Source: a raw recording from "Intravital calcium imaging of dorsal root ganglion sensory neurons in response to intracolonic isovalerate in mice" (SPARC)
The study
The authors expose the L6 dorsal root ganglion of isoflurane-anaesthetised NaV1.8-GCaMP6s mice by laminectomy, stabilise the spine and image the ganglion by confocal microscopy. Isovalerate (200 μM) is given through a rectal catheter. A separate group gets alosetron, a 5-HT3 receptor antagonist, 10 minutes before, to test whether serotonin signalling is involved.

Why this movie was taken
It is one of many recordings from 16 female and 22 male mice, collected to compare neuron activity at baseline and after isovalerate, with or without alosetron. This mouse is in the alosetron plus isovalerate group and has at least two other files. Grey is GCaMP6s in NaV1.8 neurons (brighter when calcium rises). Single panel, 1.66 µm per pixel, 247 frames over about 250 s (about 1 frame per second). Which protocol step this file covers, and whether or when an enema is given in it, is not recorded. Images are lightly smoothed, gamma 0.7, not corrected for movement; contrast is fixed within the movie but set separately for each movie, so brightness cannot be compared between movies. The recording was not chosen for its content and may be uneventful.

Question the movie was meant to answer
Do any neurons in the ganglion change their calcium signal during the recording, and if so which, when and how?

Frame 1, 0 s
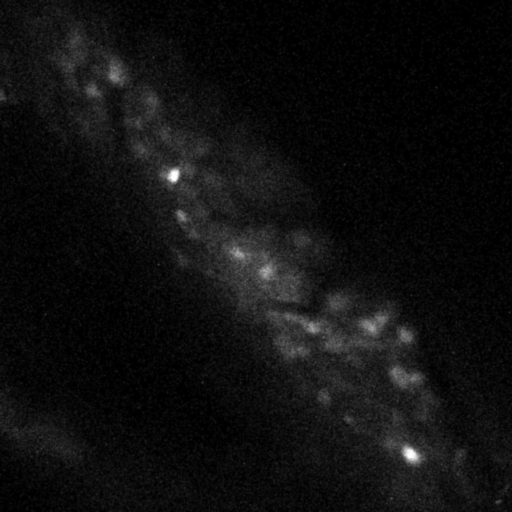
The L6 dorsal root ganglion holds the cell bodies of sensory neurons whose peripheral axons reach the colon, other pelvic organs, skin and muscle, and whose central axons enter the spinal cord. GCaMP6s here reports calcium in NaV1.8 neurons, mostly nociceptors and other small-to-medium afferents. When such a neuron fires, spikes invading the soma open voltage-gated calcium channels, and the sensor brightens within about a second and decays over seconds. In the colon, isovalerate, a microbial fatty acid, is known from other work to make enterochromaffin cells release serotonin, which can excite afferent endings through 5-HT3 channels. Alosetron should block that step, although this file does not say whether drug or isovalerate is on board.

At the start most of the labelled neurons appear to rest at low calcium: somata strung along the oblique ganglion are dim, some blurred because they lie out of focus. Two compact cells, one midway along the upper half and one near the lower end, are far brighter. They may be spontaneously active, calcium-loaded from surgical injury, or simply rich in sensor; one frame cannot separate these. A thin process leading to one moderately bright profile is probably an axon. Any response must appear as a change from this baseline.

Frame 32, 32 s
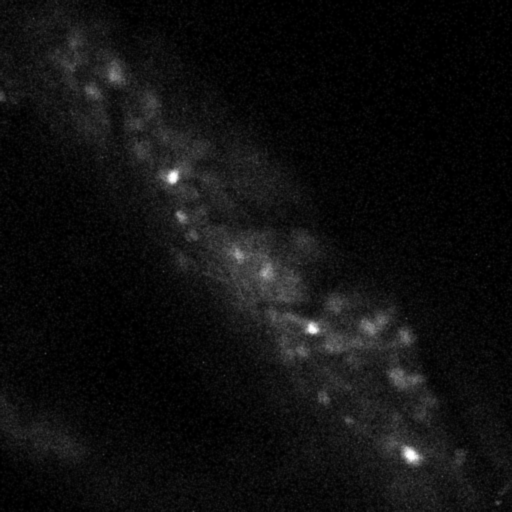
Two neurons are already active in the first half-minute. The main one, a small neuron at the end of the thin process in the lower half of the ganglion, has raised its calcium three times. Its GCaMP6s signal doubled within the first 2 s, rose again more weakly at 7 s and was low from about 14 to 28 s, then roughly tripled in about one second at 29 s and was already falling at 32 s. So abrupt a rise in a single soma suggests a short burst of spikes opening voltage-gated calcium channels. The attached process did not brighten and most neighbouring somata kept their level, so a focus shift or tissue movement is an unlikely cause.

A dimmer neuron about 60 µm away behaved differently: its signal rose to about twice its low level in the first 4 s, stayed up to about 18 s and sank to rest by 28 s, as expected of slower or more sustained firing. With no recorded stimulus time, spontaneous or injury-related firing is as plausible as a colonic input, and two cells say nothing about alosetron. The two brightest cells stayed bright without obvious transients, which fits sustained high calcium or abundant sensor, although their display near white could hide small changes.

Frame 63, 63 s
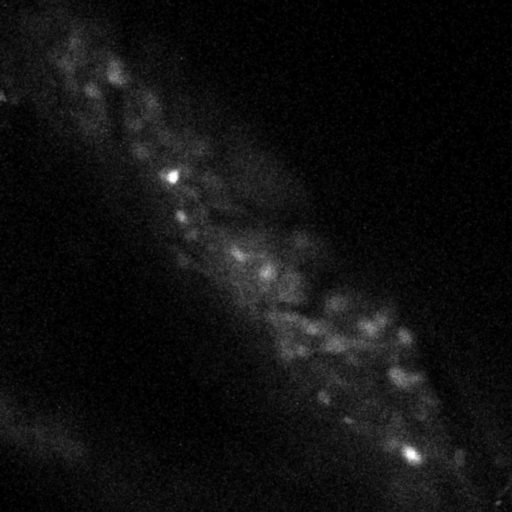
The active neuron at the end of the thin process has fired twice more and cleared its calcium each time. Its GCaMP6s signal fell from the 29 s event to near rest by 36 s, then jumped again at 37–38 s to an equal peak, was low by 47 s, jumped a third time at 54 s and was back near rest by 60 s. Rises take one or two seconds and the fall to half takes about two to five, as expected when calcium entry stops and plasma-membrane pumps, endoplasmic reticulum and mitochondria, none visible here, remove calcium while the sensor unbinds slowly. These are separate short bursts rather than one long discharge, since the soma nearly emptied its load between them.

The return to a low level argues against lasting calcium overload in this cell. The dimmer neuron nearby also rose again, by about 45% from 43 to 49 s and again near 60 s. Its rises do not line up with the first cell's, so the two have no obvious shared trigger. The rest of the ganglion shows no abrupt event.

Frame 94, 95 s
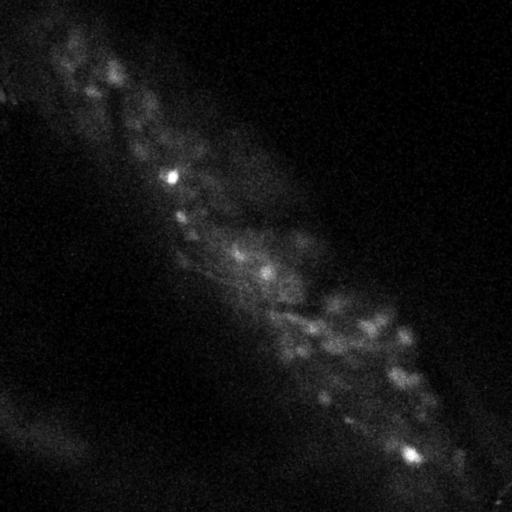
The same neuron at the end of the thin process has fired two more bursts after about 20 s of rest. Its GCaMP6s signal was low from about 61 to 79 s, jumped to nearly twice that level at 80–81 s, fell partway by 84 s, then jumped higher at 86–87 s and was near its low level again by 94 s. The first, smaller rise probably reflects fewer spikes, and the second a stronger burst arriving before the soma had fully cleared the first load. The intervals between bursts so far are uneven, which supports irregular intermittent firing. The drive could be intrinsic excitability, surgical irritation or occasional input from its peripheral ending; with no known stimulus time these events cannot say which, or whether the cell serves the colon.

The process looks more sharply defined at 95 s, but so does a fine fibre elsewhere in the ganglion, so a small focus shift is likelier than axonal calcium entry. A faint soma near the lower end of the ganglion rose by about half near 78 s, a possible small transient in another cell. The dimmer neuron nearby stayed at rest. The two brightest cells show no transient, though their centres are at the display limit.

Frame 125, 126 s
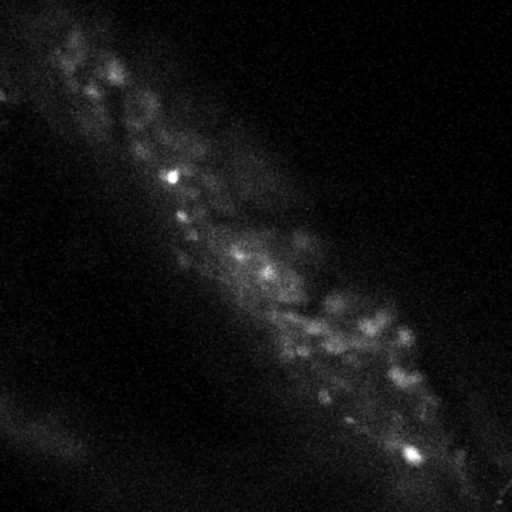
The neuron at the end of the thin process has fired again, at full strength and then more weakly. Its GCaMP6s signal jumped at 95–97 s to match the 87 s peak, fell to half within about 3 s and was near rest by about 106 s; a smaller but abrupt rise of about one half followed at 115 s and was gone by about 120 s. The weaker event probably reflects fewer spikes. The process and adjacent somata did not brighten with it, so it is not a focus effect.

The dimmer neuron about 60 µm away also became active. Its signal doubled from about 95 to 102 s and returned to rest only by about 114 s, then rose again at 122–124 s. Its first rise started within a second or so of the main cell's burst, but one coincidence is weak evidence for a common input, and most of their events fall apart. Its slower course fits more sustained firing, slower clearance, or a soma seen partly out of focus. One large cell in the upper ganglion now looks like a ring, probably because focus cuts through its cytoplasm around a nucleus that largely excludes the sensor, rather than because calcium rose abruptly. Two intermittently active cells still fit background firing, and without a stimulus time they cannot show that alosetron blocked anything.

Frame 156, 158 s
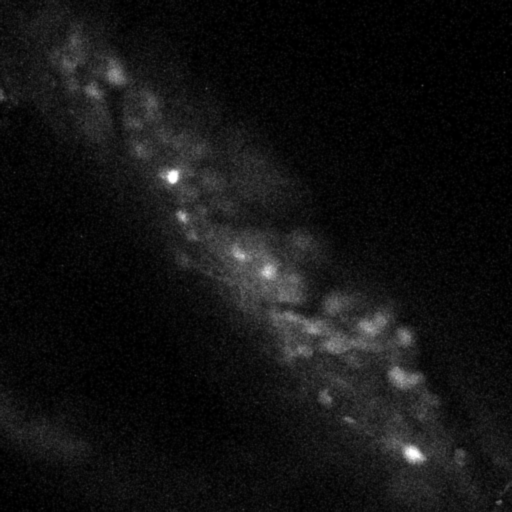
The intermittently active neuron at the end of the thin process has fired one moderate burst and then gone quiet. Its GCaMP6s signal jumped at 132–133 s to about 1.8 times its resting level, fell to half in about 3 s and was near rest by 138 s, where it stayed to 158 s. Its firing has probably paused since, or dropped to isolated spikes that add too little somatic calcium to stand out. The dimmer neuron nearby let its signal fall to rest by about 136 s and also stayed quiet.

Beneath these events, a slow change has built up across the ganglion. Resting somata, fibres and the haze between them have brightened gradually and are now about 40% above the start, while tissue beside the ganglion has barely changed. This could mean slow calcium accumulation in many neurons, but a rise so smooth and shared even by the fibres and haze would equally fit gradual movement of the ganglion toward the focal plane or clearing of overlying fluid. The signal cannot separate these, so it is no evidence of injury-related loading. Without a known enema time, the pause in firing could be baseline, a blocked response or no colonic drive.

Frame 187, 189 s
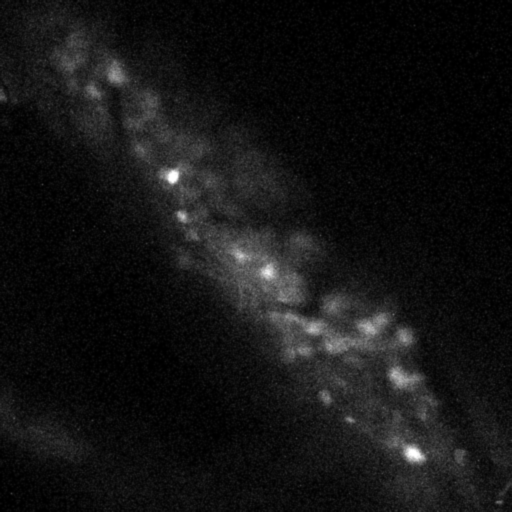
The neuron at the end of the thin process has ended a pause of nearly 40 s with a larger and longer calcium transient than any of its earlier ones. Its GCaMP6s signal was low to 170 s, jumped at 171 s, stayed near the display limit from 172 to 180 s, and had fallen about halfway by 182 s, approaching rest by 187 s. Earlier events peaked for only a second or two, so this plateau suggests a train of spikes sustained for several seconds that kept calcium entering faster than the soma could remove it. The clipped display hides the exact peak. The fall within several seconds shows that the cell can still clear a large load.

The adjacent process and neighbouring somata did not brighten with it, so a focus shift is unlikely. The cell settles slightly above its level at 158 s, but so do resting neurons around it, as the slow brightening across the ganglion continues, so incomplete clearance need not be the reason. One faint soma at the upper end of the ganglion rose briefly by about a third at 182 s, a possible small transient in another cell. With no recorded stimulus time, the long burst could be spontaneous, injury-related or sensory firing, and it is not evidence about alosetron.

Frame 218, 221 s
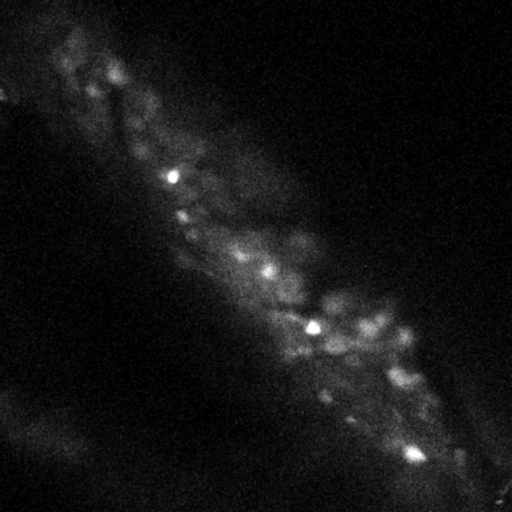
The intermittently active neuron at the end of the thin process has returned to strong firing, with a cluster of bursts. Its GCaMP6s signal stayed low from 189 to 207 s, jumped at 209 s, rose further at 211 s to near the display limit, eased to about two-thirds of that by 218 s, then jumped again to the limit by 221 s. The 209 and 211 s steps are probably two discharges in quick succession, and the later jump a further burst arriving before the soma had cleared the load. Stacked in this way, calcium stays high between bursts instead of returning to rest.

The process and neighbouring somata did not brighten with the soma, which again argues against a focus shift and against a shared drive detectable across the ganglion. The dimmer neuron nearby had its own brief rise of about 40% at 197–202 s, while the main cell was quiet, which suggests that the two fire independently here. The slow brightening of the whole ganglion has levelled off since about 200 s, roughly 55% above the start. Repeated firing in one neuron suits ongoing spontaneous or irritation-driven activity, but an unrecorded peripheral input remains possible.

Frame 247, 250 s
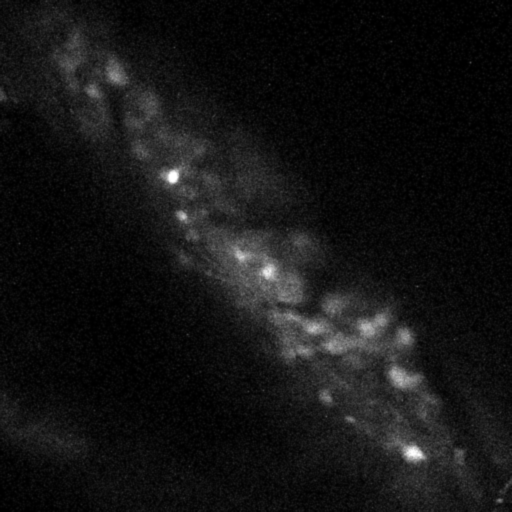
The neuron at the end of the thin process fired two more strong bursts and then settled. Its GCaMP6s signal fell from the 221 s peak to about two-thirds by 227 s, jumped again at 228 s nearly to the display limit, was close to its low level by 237 s, jumped once more at 239–240 s and was back near that level by about 246 s. Each rise took one or two seconds and each fell halfway in about three to four, so the soma still cleared short bursts efficiently. The process and most neighbouring somata did not follow it. The dimmer neuron nearby rose by about a quarter at 229–235 s, and one soma nearer the lower end brightened gradually by about a third between about 229 and 240 s; the latter is less certain, because it borders a brighter cell and small movement could contribute.

Over the recording, then, one neuron fired brief, irregular bursts and a second, dimmer one rose more slowly on several occasions. The main cell's late peaks look taller partly because its resting level rose with the rest of the ganglion; relative to that level they are no larger than the early ones, although clipping hides their full height. Without an enema time or an untreated comparison, this says nothing about isovalerate or alosetron.

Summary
Sensory neurons in the L6 ganglion carry signals from the colon, other pelvic organs, skin and muscle; colorectal neurons are reported to be under 10% of its cells (PMC6513768). When one fires, calcium enters its soma through voltage-gated channels, and pumps and stores then clear it; GCaMP6s follows this with a lag.

Over 250 s one small neuron at the end of a thin process in the lower half of the ganglion fired repeatedly. It showed abrupt transients near 2, 29, 38, 54, 81, 87, 97, 115 and 133 s, a pause, a long one at 171–180 s, and a final cluster at 209–211, 221, 228 and 240 s. Most rose in one or two seconds and fell halfway in about two to five, so the cell probably fired short bursts and kept its ability to remove calcium. A dimmer neuron about 60 µm away rose more slowly. Two compact cells stayed bright throughout. The whole ganglion also brightened gradually by about 55%, levelling off near 200 s.

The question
Yes. One neuron clearly changed its calcium signal, with about 15 transients including a weak one at 7 s. The 171–180 s event was the longest; those at 7, 81, 115 and 133 s were smaller. A second neuron also changed, with raised signal at about 2–20, 43–49, 60, 95–112, 122–130, 197–202 and 229–235 s; the strongest, near 102 s, doubled its level. A few faint somata may have had single small transients. The process and most neighbours did not rise with the main cell, which argues against movement or focus. The movie therefore answers which, when and how for clear changes. It cannot say why: with no enema time, the cells' targets unknown and no untreated comparison, it does not test isovalerate or alosetron.

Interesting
The main cell fired in irregular clusters, with a pause of nearly 40 s before its longest event. This could be intrinsic bursting, surgical irritation or peripheral input. There is no clear acceleration: bursts were as closely spaced at 81–97 s as at the end. The next file from this mouse shows the same field, and there both active neurons fired again, so their activity is not confined to this file. Longer recordings, lidocaine on the peripheral nerve, which has been used to identify spontaneous firing in this way (PMC11017743), and colonic retrograde tracing would help locate the drive.

The slow brightening affected somata, fibres and haze, most strongly in the middle and lower ganglion, and hardly affected tissue alongside. Four other recordings from the dataset, two of them from this mouse, dimmed slightly instead. Slow calcium accumulation is possible, but drift toward the focal plane or clearing of overlying fluid would also fit. That the rise occurred is certain; its cause is not. Volume imaging with a calcium-insensitive reference label would test it.

Two cells stayed very bright, possibly through calcium overload, abundant sensor or autofluorescence. They show no transients, but their centres are at the display limit, which could hide changes. Lower-gain imaging, the same reference label, a brief potassium challenge and a viability dye would separate these.

